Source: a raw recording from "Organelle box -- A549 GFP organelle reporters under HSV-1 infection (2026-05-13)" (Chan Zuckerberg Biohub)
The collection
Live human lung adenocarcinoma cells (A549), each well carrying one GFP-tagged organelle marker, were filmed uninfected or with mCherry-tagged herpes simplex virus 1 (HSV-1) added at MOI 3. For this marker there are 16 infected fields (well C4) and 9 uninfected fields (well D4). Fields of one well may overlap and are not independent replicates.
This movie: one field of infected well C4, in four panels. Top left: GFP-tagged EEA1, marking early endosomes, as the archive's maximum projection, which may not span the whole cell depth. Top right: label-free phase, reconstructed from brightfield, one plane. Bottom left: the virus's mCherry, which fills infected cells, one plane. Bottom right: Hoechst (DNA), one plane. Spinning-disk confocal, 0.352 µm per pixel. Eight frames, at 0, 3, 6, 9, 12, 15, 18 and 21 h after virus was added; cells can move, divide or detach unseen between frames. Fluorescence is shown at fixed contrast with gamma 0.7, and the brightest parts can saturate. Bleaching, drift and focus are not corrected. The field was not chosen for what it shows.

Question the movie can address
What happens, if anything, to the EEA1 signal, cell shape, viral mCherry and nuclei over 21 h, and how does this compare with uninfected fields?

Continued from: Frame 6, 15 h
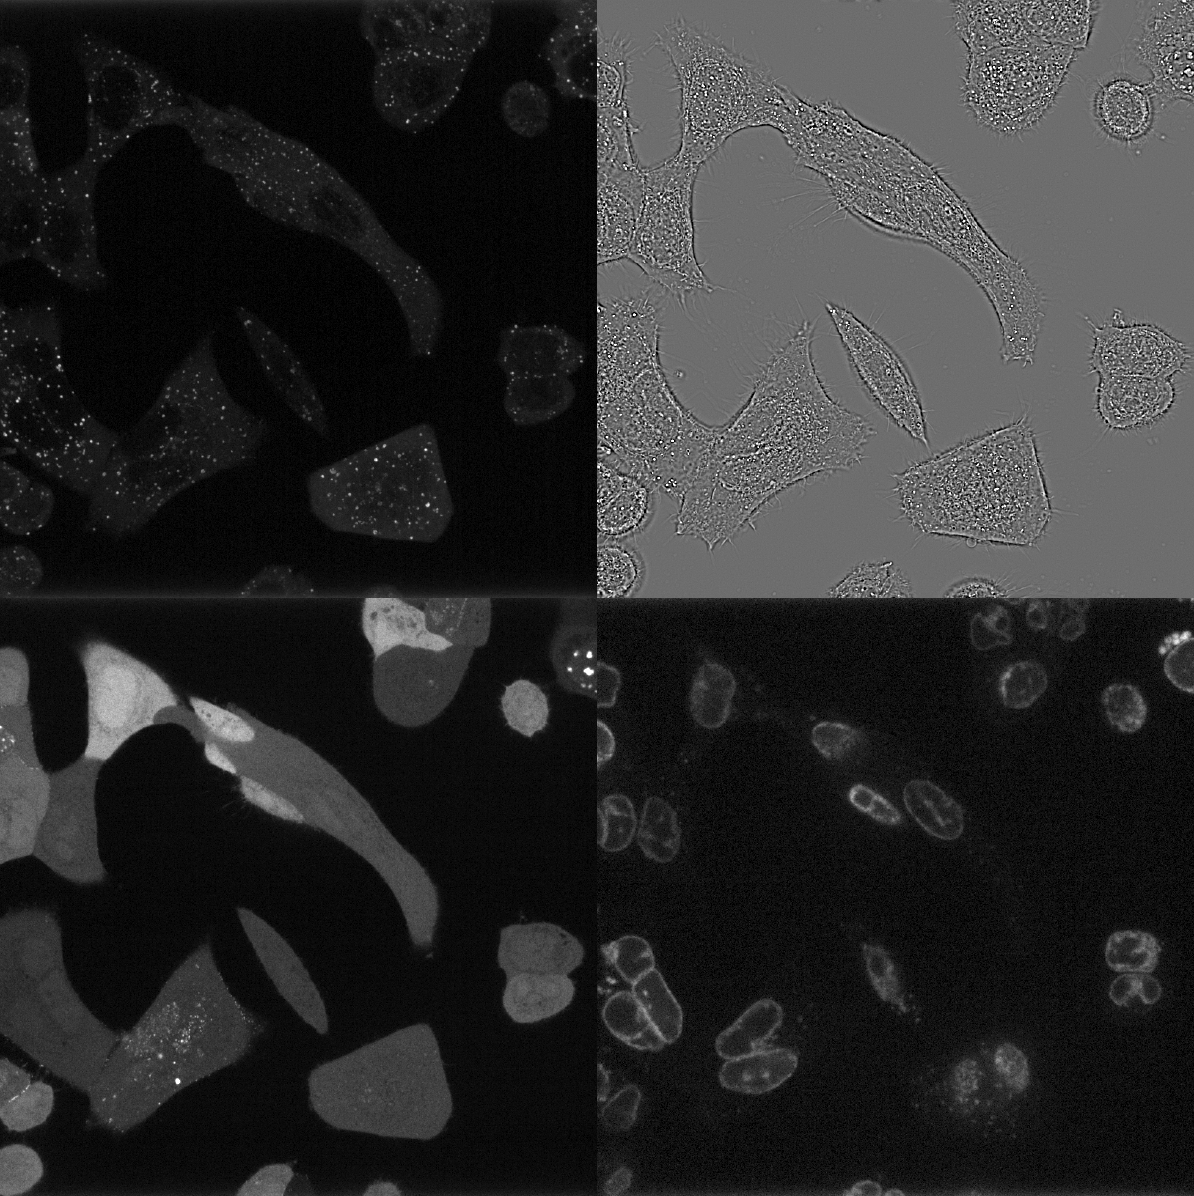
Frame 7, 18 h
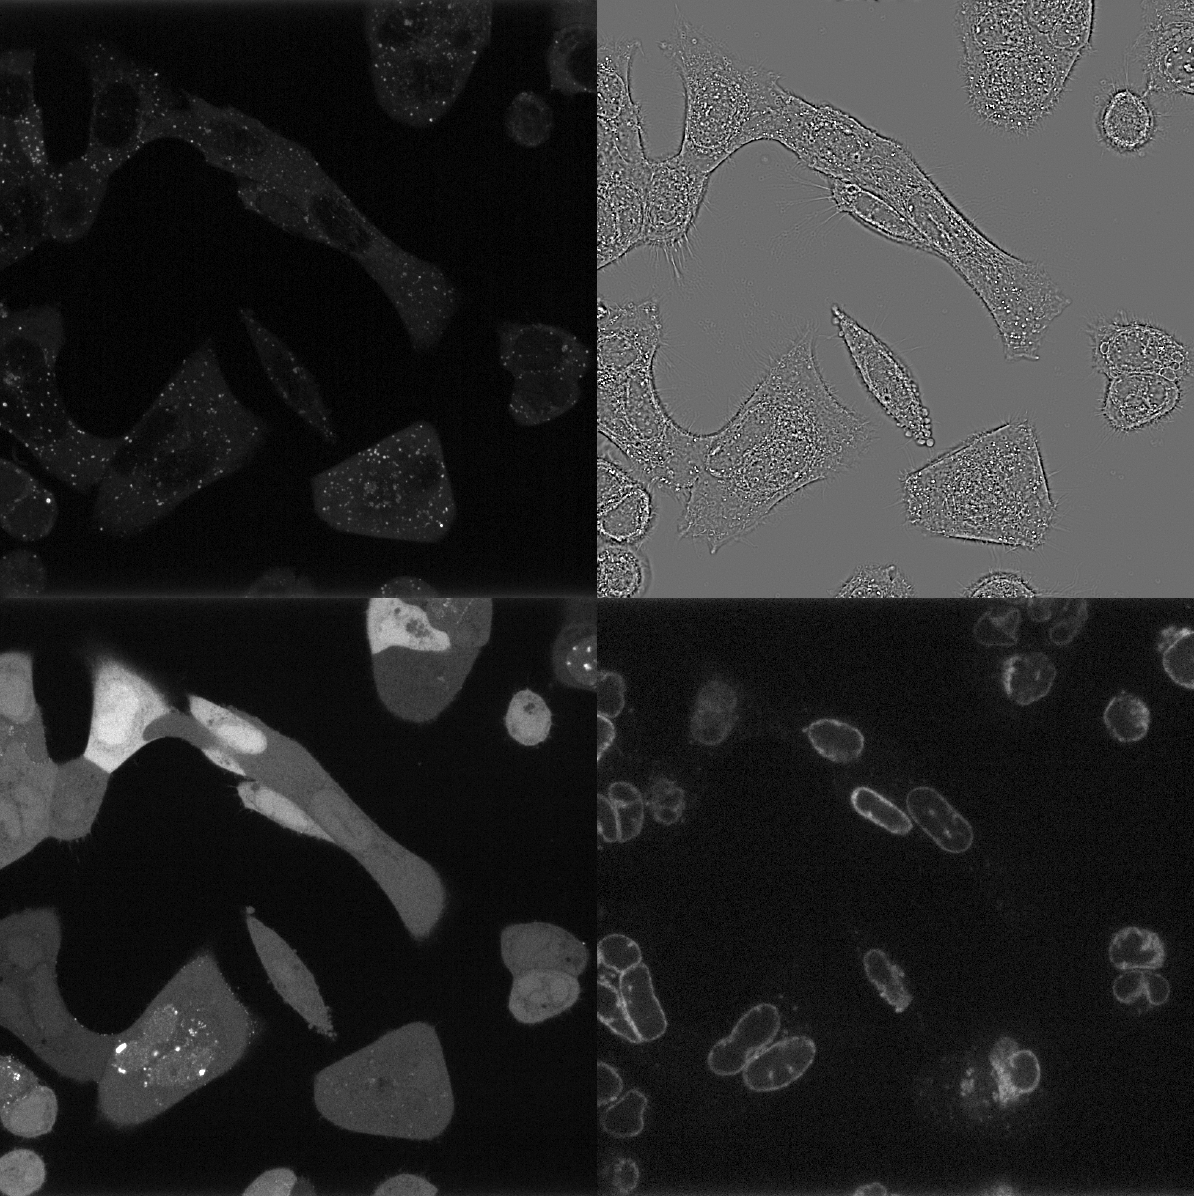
Infection is now in its late phase: the nuclei are still being remodelled and some cells show surface damage. In the lower of the bright cells beside the long cell, the two Hoechst-bounded hollows at 15 h now appear as one oval hollow, consistent with viral replication compartments merging, although nuclear rotation through the plane could contribute. mCherry has risen further in the triangular cell, strongest in its nucleus. The spindle cell is blebbing at both tips, perhaps an early sign of cortical failure or death, but it remains attached, and similar blebs at its lower tip at 9 h had receded by 12 h.

EEA1 puncta are sparser and dimmer in the multinucleate cell beside the broad lower cell, while the four-sided cell retains bright puncta. Near the centre of that cell, GFP also shows irregular clusters, the largest coinciding with Hoechst-positive material outside the nuclei. These clusters may therefore be a lysosomal or other mixed compartment and not simply enlarged early endosomes. The extended filament network has not returned in the long cell.

In the broad lower cell, the brightest mCherry granules are now larger bodies around the nuclei, typically about 2 µm² against 1 µm² at 15 h in this plane. Fusion of endocytic or lysosomal compartments is possible, as are viral protein aggregates or movement through focus. The long cell has broadened its far end, so it can still spread.

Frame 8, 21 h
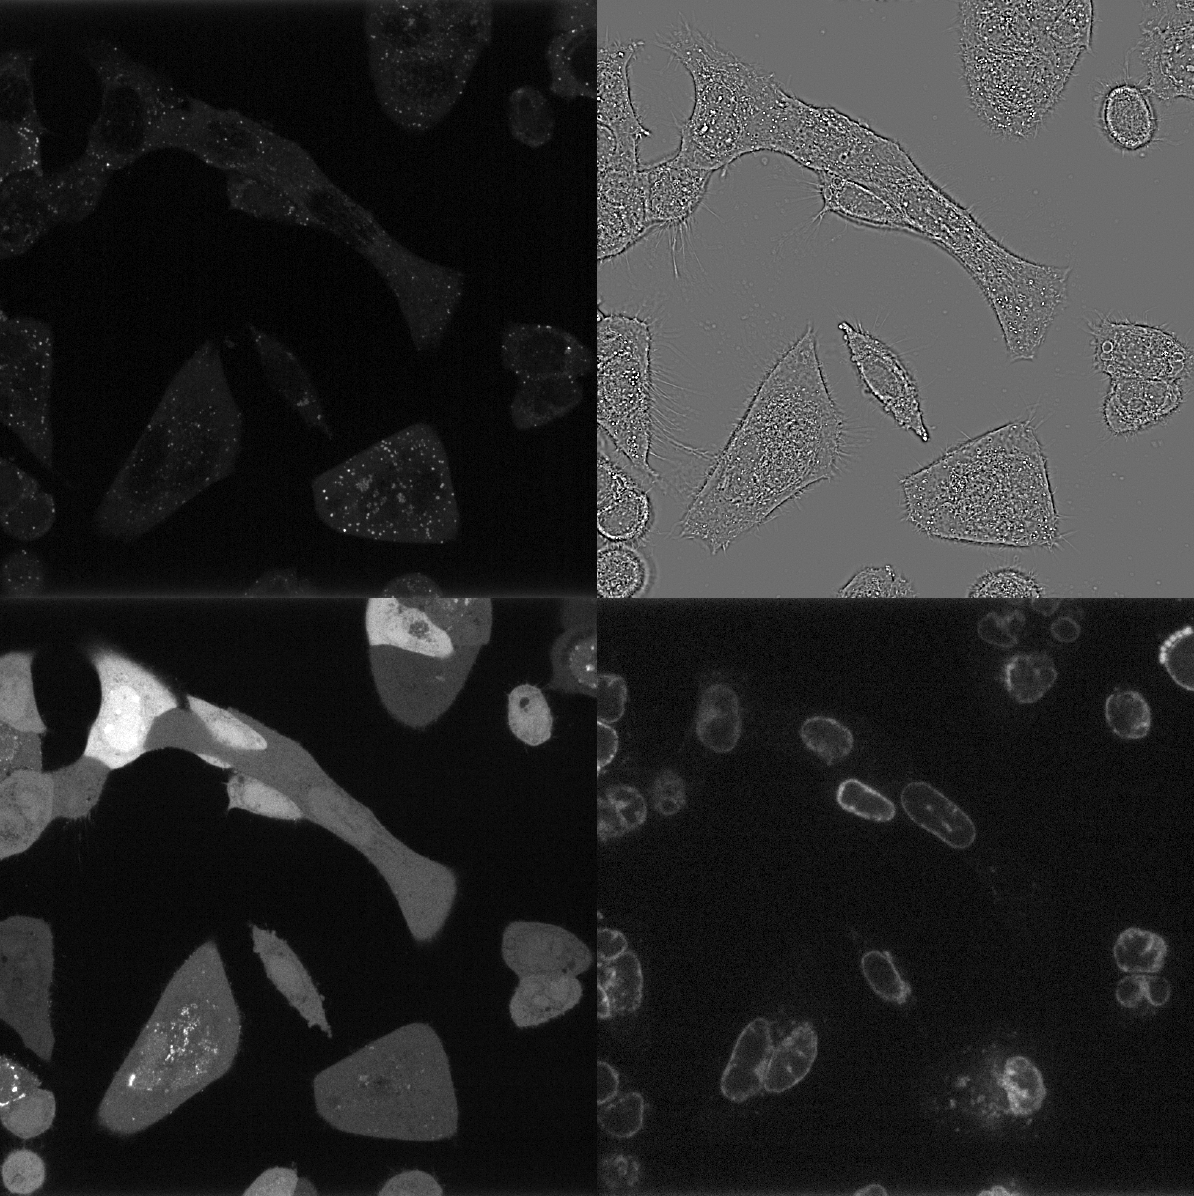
Infected cells are still losing contacts, while endosomes take different courses in neighbouring cells. The multinucleate cell has pulled away from the broad lower cell, leaving long retraction fibres, so adhesion and contractility are still being remodelled. In the four-sided cell, the irregular GFP bodies seen near its centre at 18 h are larger and lie beside bright puncta. The largest coincides with both a faint mCherry patch and Hoechst-positive material outside the nuclei, so it is probably a mixed degradative compartment or aggregate, and the movie cannot show that it is an enlarged early endosome. Autofluorescence could add to it. Most other cells keep only small, dim puncta, whereas uninfected fields still hold nearly their starting density of puncta at 21 h, so bleaching explains little of the loss.

In the broad lower cell, the larger mCherry bodies have mostly been replaced by many small granules between its two nuclei, with a large one remaining, which weakens the 18 h idea of progressive fusion. The spindle cell stays attached but its margin is still knobbly, so its surface has not clearly recovered. The triangular cell's mCherry-rich nucleus now contains brighter foci, possibly viral assemblies.

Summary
EEA1 is recruited to early endosomes by Rab5 and PI3P and tethers them for fusion, so its puncta report both the endosomes and this recruitment. At 0 h, flat A549 cells carried many puncta and no viral mCherry. By 3 h the reporter was just detectable in two cells and chromatin was already displaced in the earliest expresser and its neighbour, while others without detectable mCherry had contracted. By 6 h the island had opened and retraction fibres marked lost attachments.

From 9 to 21 h mCherry appeared in nearly all visible cells, at different levels, hollow nuclei became common, and several neighbours had probably fused by 9 h. EEA1 puncta mostly became smaller, dimmer and fewer. One long cell showed EEA1 filaments at 12 h that were gone at 15 h. The four-sided cell kept bright puncta and, from 18 h, held irregular GFP bodies that partly coincide with Hoechst and mCherry. Most cells stayed attached.

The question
Infected and uninfected fields differ clearly. In three infected fields, this one included, detectable EEA1 puncta fell from 62–71 to about 12 per 1000 µm² of cell area between 0 and 21 h, and mean GFP over the cells fell by 59–66%. In three uninfected fields puncta stayed near 70–78 per 1000 µm² and GFP fell by only 17–26%, so bleaching accounts for a minor part if both wells received the same exposure. Cells covered 66–75% of the infected fields at 0 h and 53–57% at 21 h, whereas uninfected cells spread or multiplied from 65–82% to 88–96%. No viral mCherry signal developed in the uninfected fields, and their nuclei did not become hollow.

Loss is uneven and does not simply follow the reporter: the spindle cell lost most of its puncta by 9 h, before detectable mCherry, whereas the four-sided cell kept bright puncta at 21 h. A fixed detection threshold counts dimming as loss, so the movie cannot say whether endosomes disappear or EEA1 leaves them. All infected fields come from one well and all uninfected fields from another, so the fields are not independent replicates.

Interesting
1. *Transient EEA1 filaments.* At 12 h, EEA1 loops around the long cell's nucleus and runs along its length. A cell in another infected field shows a similar perinuclear network at 12 h, gone at 15 h; none was noticed in the uninfected frames examined. EEA1 may coat tubulated endosomes or gather along microtubules, which HSV-1 ICP0 can bundle and then disperse (PMC2882321). I am confident of the pattern, but not of its cause or frequency. Faster imaging with tubulin and endosomal membrane markers, plus nocodazole, would separate these.

2. *Probable cell fusion.* The two cells that became the four-sided cell had unequal mCherry at 6 h and one even level at 9 h; the broad lower cell and its multinucleate neighbour also lost internal boundaries by 9 h. The long cell stayed separate from the cells it overlaps. Mixing differently labelled cells, with a gB-deficient virus able to enter by complementation, would test fusion.

3. *Mixed bodies and mCherry granules.* The four-sided cell's late GFP bodies may be lysosomal, aggregated or autofluorescent, and need not be enlarged early endosomes. In the broad lower cell, mCherry granules became abundant by 12 h, then shifted toward the nuclei and changed size; taken-up debris in lysosomes is likely, viral assemblies possible. LAMP1, capsid and EEA1 antibody staining, with a cell lacking the GFP tag, would distinguish them.

